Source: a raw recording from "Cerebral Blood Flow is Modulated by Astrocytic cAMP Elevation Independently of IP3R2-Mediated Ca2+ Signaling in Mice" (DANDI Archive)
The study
Astrocytes wrap the brain's blood vessels. The authors ask whether raising cAMP in mouse cortical astrocytes changes vessel diameter, and whether that needs calcium release through the IP3 receptor type 2. They express bPAC, a bacterial enzyme that makes cAMP under blue light, in astrocytes by AAV.

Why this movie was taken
It is one of several recordings of astrocyte calcium in bPAC mice given a 200 ms or 1 s blue pulse; it was not chosen for what it shows and may be uneventful. Female C57BL/6J mouse, 10 weeks, ketamine-xylazine anaesthesia; somatosensory cortex from above, one-photon macroscope. Left: red calcium indicator in astrocytes (brighter when calcium rises); vessels are dark, single cells not resolved. Right: smoothed change from the first 14 s (mid-grey none, white brighter, black dimmer; -62.7% to +62.7%). Blue light is on at 14.2 to 14.4 s; an even flash then is light leak. The clip runs 0 to 89.4 s, 150 frames about 0.6 s apart, each averaging 3 raw frames, cut from a longer recording. Blood volume, movement and bleaching also change brightness; none is corrected. Scale not recorded; the view may be rotated or mirrored.

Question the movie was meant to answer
Does the astrocyte calcium signal change after a brief blue-light pulse, and if so when, where and in which direction?

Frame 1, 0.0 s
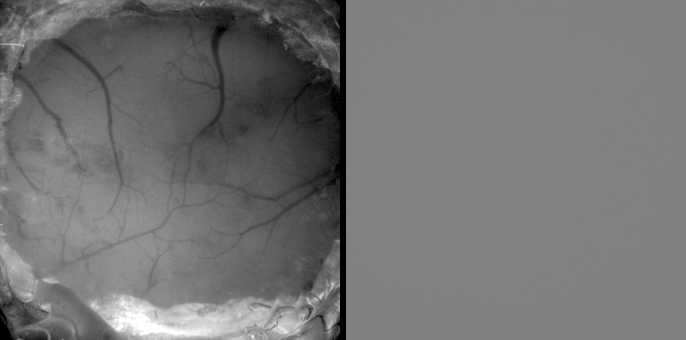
The astrocytes of this somatosensory cortex are at rest, before any blue light. They tile the tissue and wrap the vessels with endfeet, so each can sense nearby neurons and act on vessel walls. The calcium indicator they carry gives the diffuse glow between vessels, pooled from many unresolved cells. Pial arteries and veins branch across it as dark lines because they lack indicator and their haemoglobin absorbs light. Duskier patches between branches probably reflect more blood or weaker indicator expression.

In other work, astrocyte calcium rises mostly when Gq-coupled receptors, such as those for noradrenaline, generate IP3 and open IP3 receptor type 2 on the endoplasmic reticulum. Ketamine-xylazine tends to quiet this signalling. The blue pulse will bypass receptors: bPAC will convert ATP to cAMP inside the astrocytes, and cAMP should persist beyond the light until phosphodiesterases clear it. Whether that cAMP changes calcium, through PKA, Epac or an indirect route, is the question.

The change map is nearly uniform mid-grey, so indicator brightness sits close to its pre-pulse average everywhere, with no local calcium event evident. One frame cannot show whether the baseline is steady, and later shifts in blood volume could also alter the signal.

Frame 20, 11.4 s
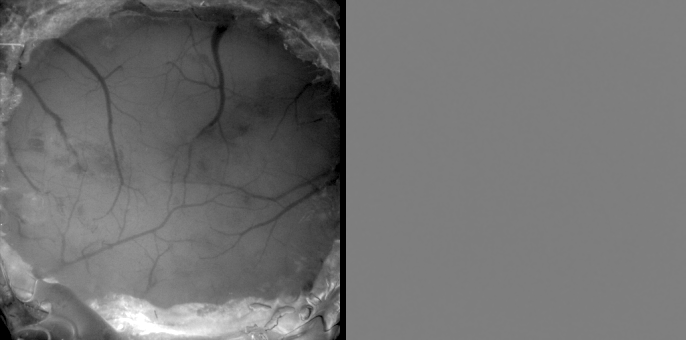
The astrocyte network stays at rest through these 11 s before the blue pulse: no patch of cortex brightens or dims on its own, and no calcium wave crosses the field. The change map remains almost featureless, at most settling a shade darker everywhere since the start. A uniform drift that small is more likely indicator bleaching than a fall in calcium, though one pooled signal cannot separate them. Small or unsynchronised calcium events in single astrocytes or their endfeet could still be occurring, averaged away among many cells.

The pial vessels keep their course and apparent calibre, so no large change in vascular tone or blood volume is evident either. This quiet is what ketamine-xylazine would favour, probably by limiting the noradrenaline-driven bursts that synchronise astrocytes in awake mice. It answers the earlier doubt about the baseline: it is steady enough that a sizeable or regional change after the pulse should stand out.

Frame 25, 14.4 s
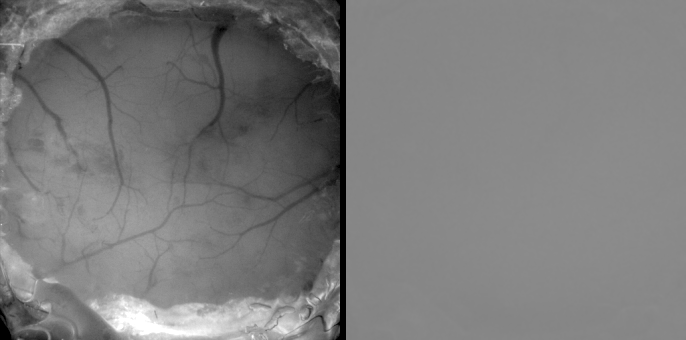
The blue pulse has just reached the astrocytes, so bPAC should now be starting to convert their ATP to cAMP, but no calcium response can be read yet. Up to 13.8 s the network stayed as quiet as before. At 14.4 s the whole field brightens slightly within one frame, cortex and surrounding non-cortical rim alike, without an origin or spreading front. That fits blue light leaking into the image during the pulse. A calcium rise built from receptor-independent cAMP would be expected to take longer and to follow the expressing tissue, though a small early response could be hidden beneath the leak.

In other work, bPAC stays active for many seconds after light ends, so even 200 ms can probably drive cAMP synthesis well beyond the flash. The pial vessels show no evident change in calibre. The useful test is what indicator brightness remains, or develops, once the leak has gone.

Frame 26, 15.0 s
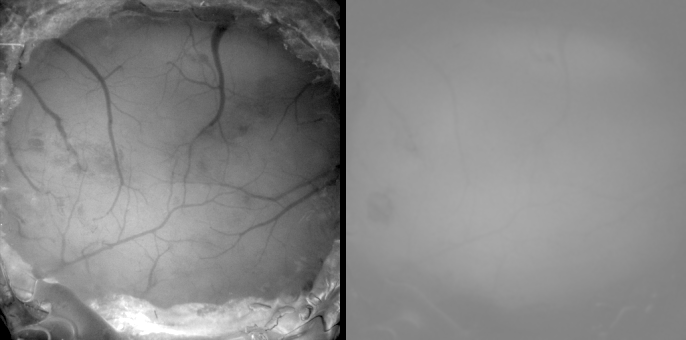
The astrocytes across most of the exposed cortex now report what looks like a fast, near-synchronous calcium rise, within about 0.6 s of the pulse. Indicator brightness climbs by roughly 10-20%, strongest over central cortex and the neighbouring part with the brightest resting signal, and least toward the far margin. The non-cortical rim returns near baseline, and the vessels and one round patch brighten less, so the change follows indicator-bearing tissue rather than the even leak. No front spreads from a single site, which fits astrocytes being driven together by light, most strongly where the light or bPAC is densest.

Underneath, bPAC's cAMP is probably starting to promote calcium release or entry, but the route is not visible. This is sooner than I expected earlier, and some red indicators brighten directly under blue light (PMC13167472), which would also follow expression. Persistence or further growth would favour calcium; prompt decay would favour that artefact. The vessels show no clear calibre change, so a blood-volume cause is unlikely this early.

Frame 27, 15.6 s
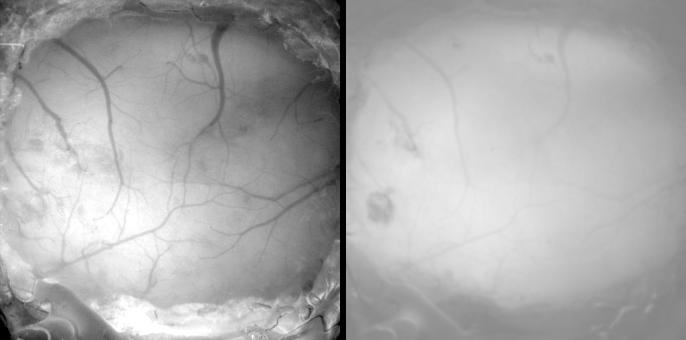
The astrocytes' calcium rise is now growing steeply and together, more than a second after the light went off. Indicator brightness over central cortex climbs from about 16% to 40% above baseline within 0.6 s, and reaches nearly 50% where the response is strongest. Because direct brightening of the indicator by blue light should peak with the pulse and then fade, this growth makes that artefact an unlikely main cause. Blue light alone is also a poor explanation: in mice without light-sensitive proteins it did not raise astrocyte endfoot calcium (PMC5290324).

The rise shows no travelling front, so the cells are probably each driven by their own bPAC rather than recruited in turn through gap junctions or ATP. cAMP, through Epac or PKA, may be promoting IP3-receptor opening, with calcium-induced release steepening the rise, but the movie cannot identify the store.

The non-cortical rim gains far less, and the round patch gains about two-thirds as much as its surroundings, perhaps because it has few expressing astrocytes or more overlying blood. The pial vessels keep their calibre, and blood volume is unlikely to account for so large a gain.

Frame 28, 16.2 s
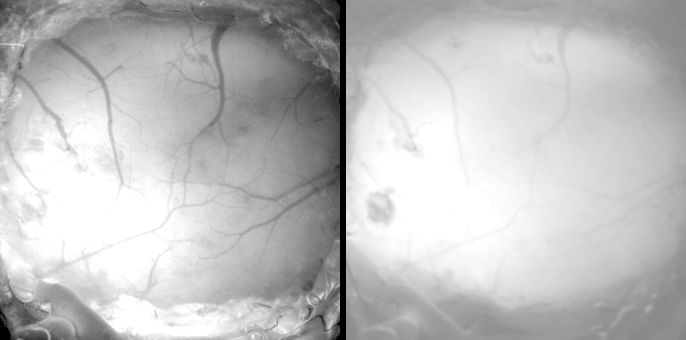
The astrocytes' shared calcium rise is still climbing but slowing. Over central cortex, where the change map is not clipped, indicator brightness goes from about 40% to 52% above baseline, a gain of 12 points against some 25 in the previous 0.6 s. Calcium release may be meeting its limits, through partly emptied stores, calcium inhibition of IP3 receptors or SERCA reuptake, though a saturating indicator would look the same.

The strongest response is in the area with the brightest resting signal, where the map reaches its +62.7% ceiling and hides the true peak. Since the map is already relative to baseline, more indicator alone should not explain this; more bPAC, stronger blue light or proportionally less background are likelier.

The round patch is brightening in step with its surroundings, at about two-thirds of their amplitude (40% against 59%), perhaps partly through light scattered from its neighbours. The pial vessels show no clear calibre change, about two seconds after the pulse.

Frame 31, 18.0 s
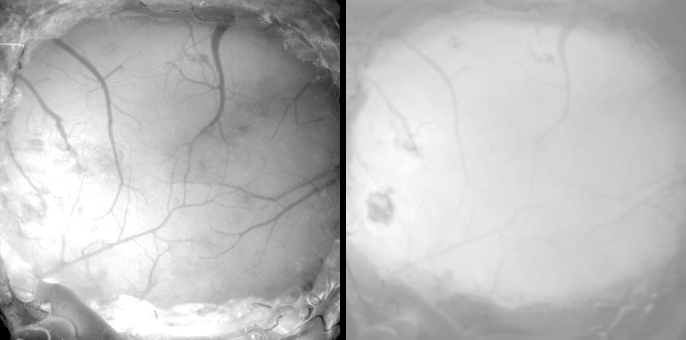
The astrocytes' shared calcium rise has peaked and is starting to reverse. Indicator brightness over central cortex tops out at about 54% at 16.8 s, some 2.5 s after the pulse, then falls to 50% at 17.4 s and about 44% at 18.0 s. The turn is not quite simultaneous: around the thick pial trunks and toward the far margin the signal barely moves until 17.4 s, and the rim is still creeping up. These areas also rose proportionally more slowly, so weaker drive from dimmer light or less bPAC probably gives a later, broader response; it is a graded lag of a few tenths of a second rather than a travelling wave. The area with the strongest response stays highest, and vessels reappear there as the signal comes off its ceiling, not because they widen.

bPAC's cAMP is probably still raised, since in other work the enzyme outlasts the light by many seconds. If so, the calcium response limits itself: IP3 receptors may be inactivating while SERCA and plasma-membrane pumps clear calcium. The drop is far faster than the baseline drift, so bleaching is a poor explanation. Incoming blood could contribute by absorbing light, but the pial vessels show no clear calibre change.

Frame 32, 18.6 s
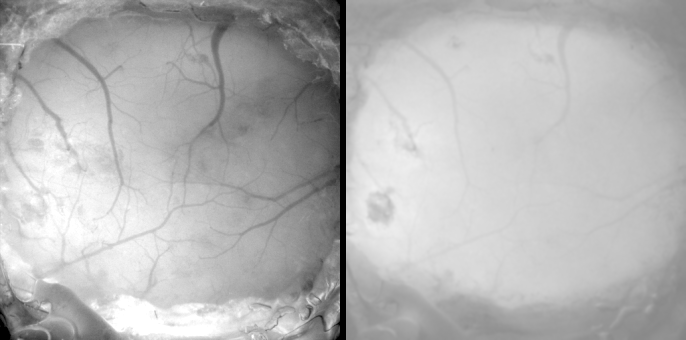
The astrocytes' calcium keeps falling across the whole cortex, about 4 s after the pulse. Indicator brightness drops by another 3-6 points within 0.6 s, to about 39% above baseline centrally. The fall is gradual beside the rise, which gained some 25 points there in one frame at its steepest. That asymmetry fits fast, self-reinforcing release followed by slower clearance, probably SERCA refilling the stores and plasma-membrane pumps exporting calcium, although slow calcium unbinding from the indicator could also stretch the decay.

Central cortex leads the recovery: it is down to about 72% of its peak, while cortex around the thick pial trunks and toward the far margin is still near 80% of its own. The regions that rose later are therefore falling later, as expected if each group of cells runs through the same rise and clearance at its own pace. The round patch falls in proportion to its surroundings, at about two-thirds of their amplitude.

The pial vessels show no clear calibre change. Absorption by added blood in smaller, unresolved vessels could deepen the fall, and this signal cannot exclude it.

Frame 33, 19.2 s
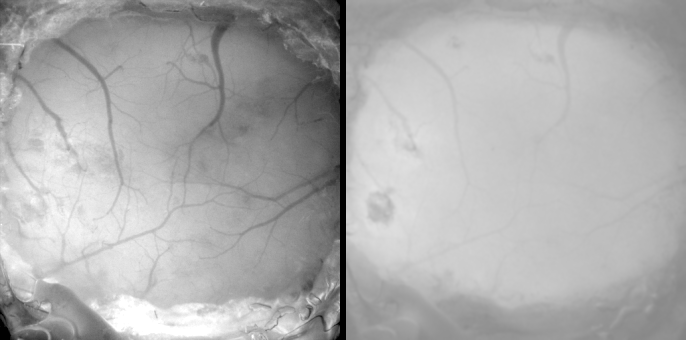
The astrocytes are still clearing calcium together, now about 5 s after the pulse. Indicator brightness drops roughly another 5 points across central cortex within 0.6 s, to about 34% above baseline, much the same pace as before. The strongest-responding area loses nearly 7 points yet stays highest, so the regional difference is narrowing. That fits removal that scales with each region's load, as expected if pumps such as SERCA and the plasma-membrane calcium ATPase work faster at higher calcium, though indicator unbinding would look similar.

The round patch loses about 4 points against nearly 7 around it, an eighth of its elevation in both cases. Its astrocytes therefore appear to clear calcium at the same relative rate; the patch differs in the size of its signal, which fits fewer responding astrocytes or more non-responding background.

bPAC's cAMP is probably still elevated, so the continued fall suggests that calcium entry or release is no longer keeping up with removal. The pial vessels show no clear calibre change; added blood in unresolved vessels could still contribute to the dimming.

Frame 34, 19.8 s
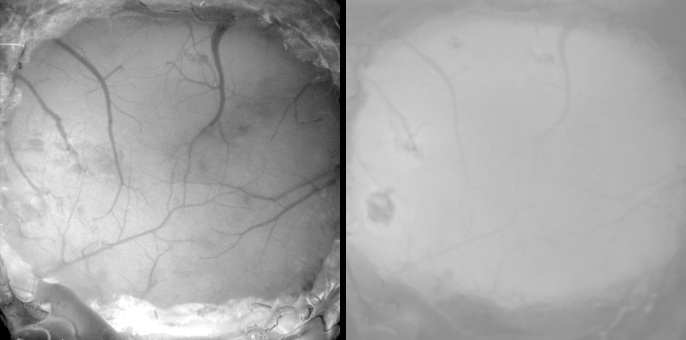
The astrocytes keep clearing calcium in step, now about 5.5 s after the pulse. Indicator brightness falls by roughly another 5 points across central cortex, to about 29% above baseline. That is a little over half its peak, 3 s after the maximum. The strongest-responding area loses slightly more and remains highest, and vessels fade from the change map as tissue brightness falls toward theirs. With bPAC's cAMP probably still raised, pumping by SERCA and the plasma-membrane calcium ATPase appears to outpace release, perhaps because IP3 receptors have inactivated.

The round patch again falls in proportion to its surroundings, losing about 4 points against their 5-6. Clearance there is no slower, so its weaker signal does not call for a different way of handling calcium.

The pial vessels show no clear calibre change. Added blood in unresolved vessels could still deepen the decline.

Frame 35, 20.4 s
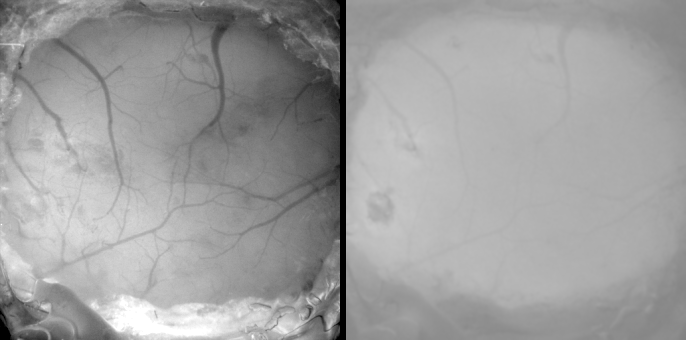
The astrocytes are still clearing calcium together, about 6 s after the pulse, with no sign of a second release. Indicator brightness drops by roughly another 4-5 points across central cortex, to about a quarter above baseline. The strongest-responding area again falls slightly more, so the regions keep converging. The step is as large as the one before although less elevation remains, so the proportional clearance is if anything at its fastest here. That suggests residual release has largely stopped opposing the pumps, though added absorption by blood would look the same.

The round patch keeps its steady two-thirds to three-quarters of the surrounding elevation, so its contrast shrinks simply because both are recovering.

bPAC's cAMP is probably still raised, yet it is not holding calcium at its peak, which suggests a transient coupling between the two. The pial vessels show no clear calibre change: their traces in the change map remain above baseline, without the darkened margins that marked widening could produce. Smaller dilations, or added blood in unresolved vessels, remain possible.

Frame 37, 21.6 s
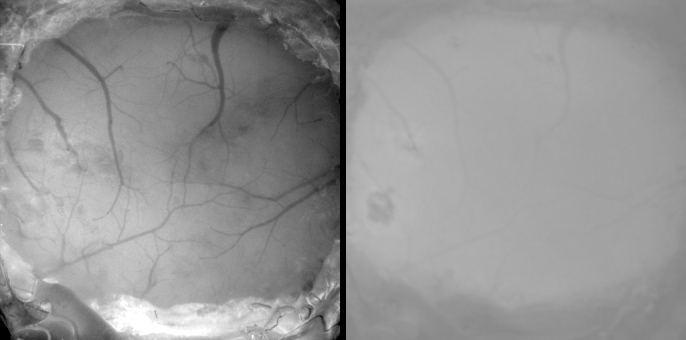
The astrocytes continue to clear calcium together, now about 7 s after the pulse, and the decline is easing. Central cortex loses roughly 6 points over these two frame intervals, to a little under 20% above baseline, or about 3 points per 0.6 s against nearly 5 earlier. This fits pumps removing less as their load shrinks.

The fall has not slowed much relative to what is left, however: about an eighth of the remaining elevation goes in each 0.6 s, as it did around 18-20 s. So the tissue does not yet seem to be settling on a raised plateau, as sustained cAMP-driven release might produce. Residual release is probably fading, although absorption by added blood in unresolved vessels could also speed the apparent decline.

The strongest-responding area remains highest, and the round patch loses the same fraction of its elevation as its surroundings. The pial vessels show no clear calibre change.

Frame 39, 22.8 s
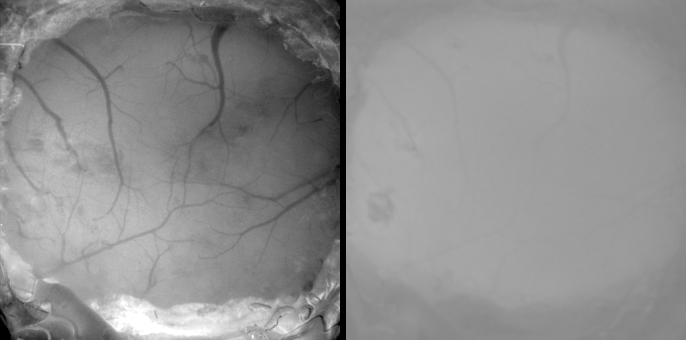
The astrocytes are still clearing calcium in step, about 8.5 s after the pulse, but each step is smaller. Central cortex loses only 3-4 points over this 1.2 s, to roughly 15% above baseline, against about 6 points over the preceding 1.2 s. Pumps such as SERCA and the plasma-membrane calcium ATPase probably remove less as the load shrinks. The proportional fall is easing too, to about a tenth of what remains per 0.6 s from an eighth before. A little residual release, sustained by lingering cAMP, could do that, but the difference is too small to tell a raised plateau from the tail of a simple decay.

The strongest-responding area is still some 4-5 points above central cortex, and the round patch stands out less as its surroundings dim towards it. No second calcium rise or travelling front appears.

The pial vessels keep their apparent calibre, and their traces in the change map remain above baseline, so no marked dilation is evident. Small diameter changes would be missed at this resolution.

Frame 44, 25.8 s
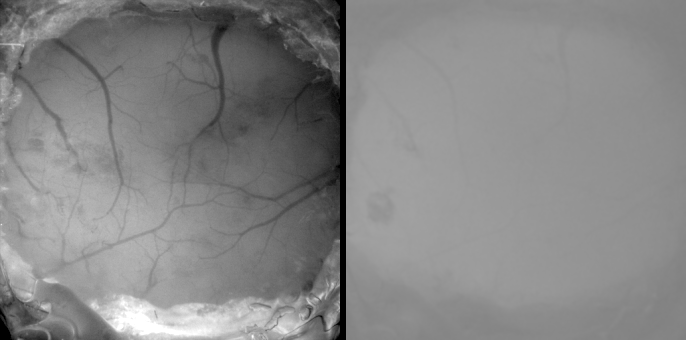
The astrocytes' calcium is now falling along a slow tail, about 11.5 s after the pulse. Central cortex loses only some 4 points over 3 s, leaving indicator brightness about 11% above baseline. It is still inching down in step across the field, with no second rise or wave.

The elevation halved in about 3 s early in recovery, but shrinks by only just over a quarter in the same time here. Fast clearance by SERCA and plasma-membrane pumps therefore seems to have given way to a slower phase. Weak release or entry sustained by lingering cAMP would produce this, but so would slower pumping at low calcium or slow indicator unbinding.

Cortex on the side away from the round patch is lower, at about 8%, but it also rose less; it keeps the same fifth of its peak as central cortex, so its astrocytes are recovering to the same extent and no extra blood is needed to explain it. The pial vessels keep their apparent calibre and their traces are fading from the change map, so marked dilation is not evident.

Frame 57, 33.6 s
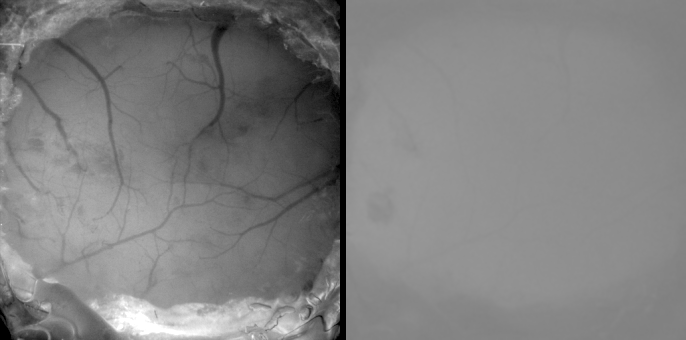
The astrocytes hold a small raised shoulder and then resume their return to rest. From about 26.4 to 32.4 s, central cortex stays at roughly 10-11% above baseline, hardly falling for 6 s; it then drops to about 8% by 33.6 s, some 19 s after the pulse. The shoulder and the drop are shared by the strongest-responding area, the round patch and the far margin.

Simple clearance should slow smoothly, not pause and restart. Weak release or entry, perhaps sustained by lingering cAMP, probably balanced the pumps for those seconds and then faded; in other cells made to express bPAC, cAMP stayed up for minutes after light (PMC5571193). Blood moving out of and back into unresolved vessels could also shape a step this small. Bleaching would, if anything, hide part of the elevation. No second rise or wave appears, so any remaining cAMP is not re-triggering synchronous release.

Most pial vessel traces keep fading from the change map. The long oblique vessel starting near the round patch looks slightly more distinct at the end, but its width stays within about 2% of rest, so a dilation is not supported.

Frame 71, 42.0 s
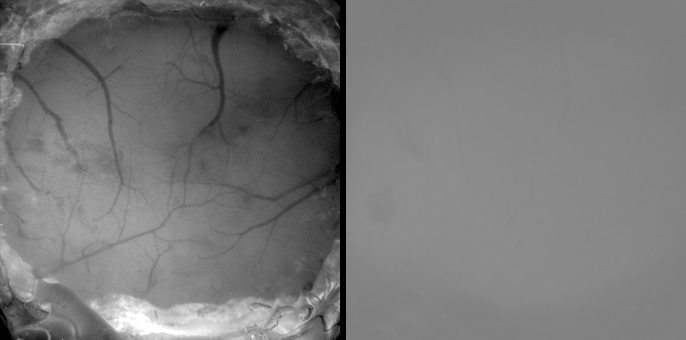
The astrocytes have nearly finished returning to resting calcium, about 28 s after the pulse. Indicator brightness over central cortex falls another 3 points or so in 8 s, to roughly 4-5% above baseline, with no new rise or wave. The fall comes in stages: about 2 points go by 36 s, the signal then holds near 5-6% until 41 s, and it slips again. The astrocytes are therefore not held on one fixed plateau; any cAMP-supported release or entry is probably fading, perhaps as phosphodiesterases remove cAMP, while pumps clear the rest.

The regions are starting to part. Cortex around the thick pial trunks loses about 5 points, to under 3%, and the rim beyond it is already just below baseline. Those areas held the larger share of their peak during early recovery, so earlier clearance of the response alone does not explain this; extra blood there, or a local calcium decline, may be adding to it.

The round patch is now only a little below its surroundings, mostly because they have dimmed towards it. The oblique vessel's distinct trace at 33.6 s fades within a second or two, so it was no lasting change. The other pial vessels keep their apparent calibre.

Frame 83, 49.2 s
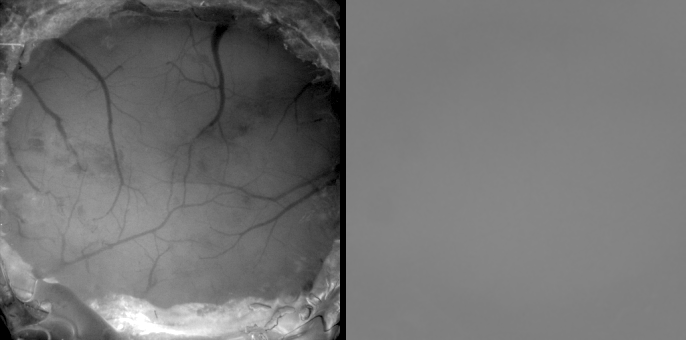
The astrocytes are now close to resting calcium, about 35 s after the pulse, but the cortex is no longer changing as one. Indicator brightness over central cortex slips by another 2-3 points in 7 s, to roughly 2% above baseline. Around the thick pial trunks it falls about 4 points, to 1-2% below baseline, while the opposite side of the cortex stays a few percent above it. The change is gradual, with no new rise or wave, so calcium removal has essentially caught up with any residual cAMP-supported release or entry. Whether cAMP has gone too cannot be told, since the coupling to calcium may have switched off first.

The regional difference does not follow the original response, which was strongest beside the round patch. A second process probably begins near the trunks, either extra blood in small vessels or a local calcium undershoot; bleaching at the pre-pulse rate would remove less than half a point in this time.

The round patch has nearly merged with its surroundings, which supports a weaker, reversible response there rather than a lasting change. The pial vessels have all but vanished from the change map and keep their apparent calibre, so no lasting large change in diameter is evident.

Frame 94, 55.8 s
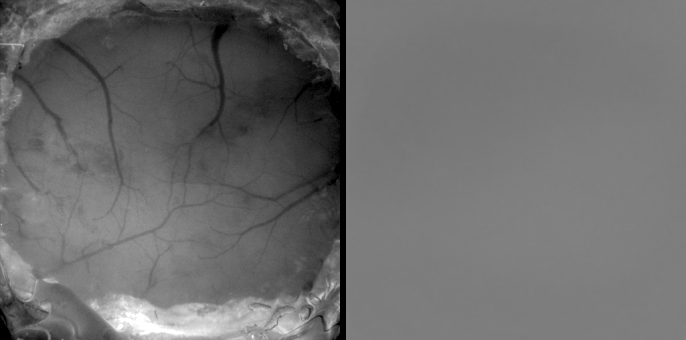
The astrocytes' calcium signal has returned to about its resting level over central cortex, 41 s after the pulse, and part of the cortex has dipped clearly below it. Indicator brightness slips by about 3 points in nearly 7 s, leaving central cortex about 1% under baseline and the cortex around the thick pial trunks about 5-6% under it, while the opposite side is still at about baseline. No new rise or wave appears, so any remaining cAMP is not re-engaging synchronous release.

The central fall is faster than over the previous 7 s, whereas simple clearance should slow as it nears rest, and it is several times faster than the drift before the pulse. A second slow process is therefore contributing, and bleaching alone cannot be it, since the dip is regional. Extra blood absorbing light is one candidate: in mice without light-sensitive proteins, blue light itself relaxes arterioles (PMC5290324). A true calcium undershoot, from depleted stores or continued pumping, is another.

The round patch is no longer distinct on the change map. The pial vessels keep their calibre to within about 2%, though dilation of smaller, unresolved vessels would be missed.

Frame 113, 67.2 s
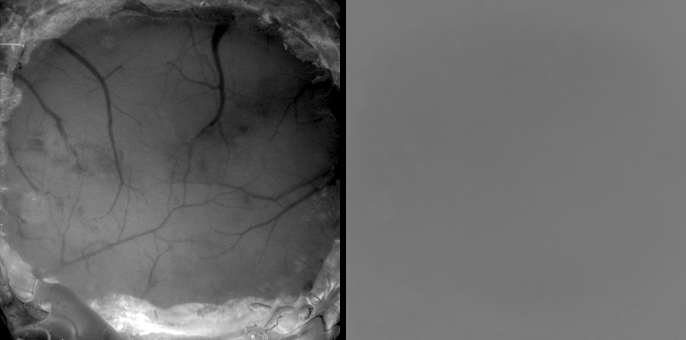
The astrocytes' pooled signal has now sunk below its resting level across the whole cortex, about 53 s after the pulse. Central cortex loses roughly another 4-5 points in 11 s, to about 6% under baseline. Cortex around the thick pial trunks loses only 2 points and settles near 7%, so the dip that began there is now being matched by the rest, with the opposite side following some 10 s behind. The outer rim stays closer to baseline. The decline is smooth, with no second rise or wave.

This is no longer simple recovery. Bleaching probably adds to it, but central cortex is falling about seven times faster than before the pulse, and bleaching would not arrive region by region. Astrocytes could be undershooting, with pumps outpacing release from partly depleted stores, sooner in some regions than others. A slow increase in blood absorbing light, beginning near the trunks, fits as well, but the pial vessels keep their calibre, leaving only small or unresolved dilation.

The round patch looks very faintly brighter than its surroundings, by about a point, so tissue that responded less is also dipping less.

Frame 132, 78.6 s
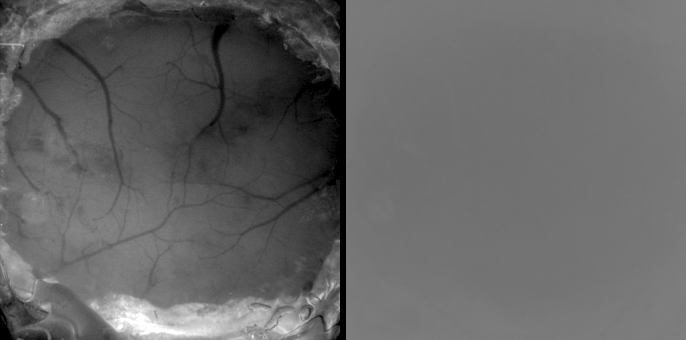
The astrocytes' pooled signal stays below its pre-pulse level about 64 s after the light, and its fall is flattening. Central cortex loses only another point or so in 11 s, against 4-5 before, and sits roughly 7% under baseline, with no second rise or wave. The cortex around the thick pial trunks has stopped falling, so most of the cortex has converged on a similar level.

If real, the slowing fits a calcium undershoot nearing its floor, with release from partly depleted stores coming back into balance with pumping. Bleaching probably contributes: the slight drift before the pulse would add up to about 3-4% by now, so it could account for perhaps half of the dip, but not for its regional start or its flattening. Extra blood in unresolved vessels remains possible, since the pial vessels keep their apparent calibre.

The round patch is now a little clearer as less dimmed than its surroundings. Its weaker rise and shallower dip fit tissue where less of the light comes from responding, indicator-bearing astrocytes, which would also make it bleach proportionally less, so it does not separate these causes.

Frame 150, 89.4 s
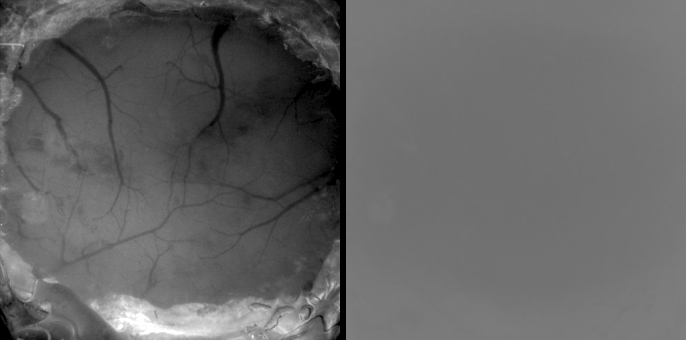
The astrocytes' pooled signal stays just below its pre-pulse level about 75 s after the light and barely moves. Central cortex loses less than half a point in 11 s, leaving it 7-8% under baseline, with no second rise or wave. The rim and round patch remain less dimmed, as both a calcium undershoot and bleaching of indicator-bearing tissue would predict. The last slow creep is about as fast as the drift before the pulse, so bleaching alone could give it; the step down that preceded it was much faster and still needs a calcium undershoot or added blood in unresolved vessels. The pial vessels keep their calibre to within about 2%.

Over the whole clip, one brief pulse was followed by a single large calcium rise across the expressing cortex, peaking about 2.5 s later and mostly cleared within some 10 s, with a low shoulder to about 32 s. The rise probably reflects bPAC's cAMP briefly promoting calcium release or entry, but without a light-only control or an IP3 receptor type 2 knockout, this movie cannot confirm bPAC as the cause or identify the calcium source.

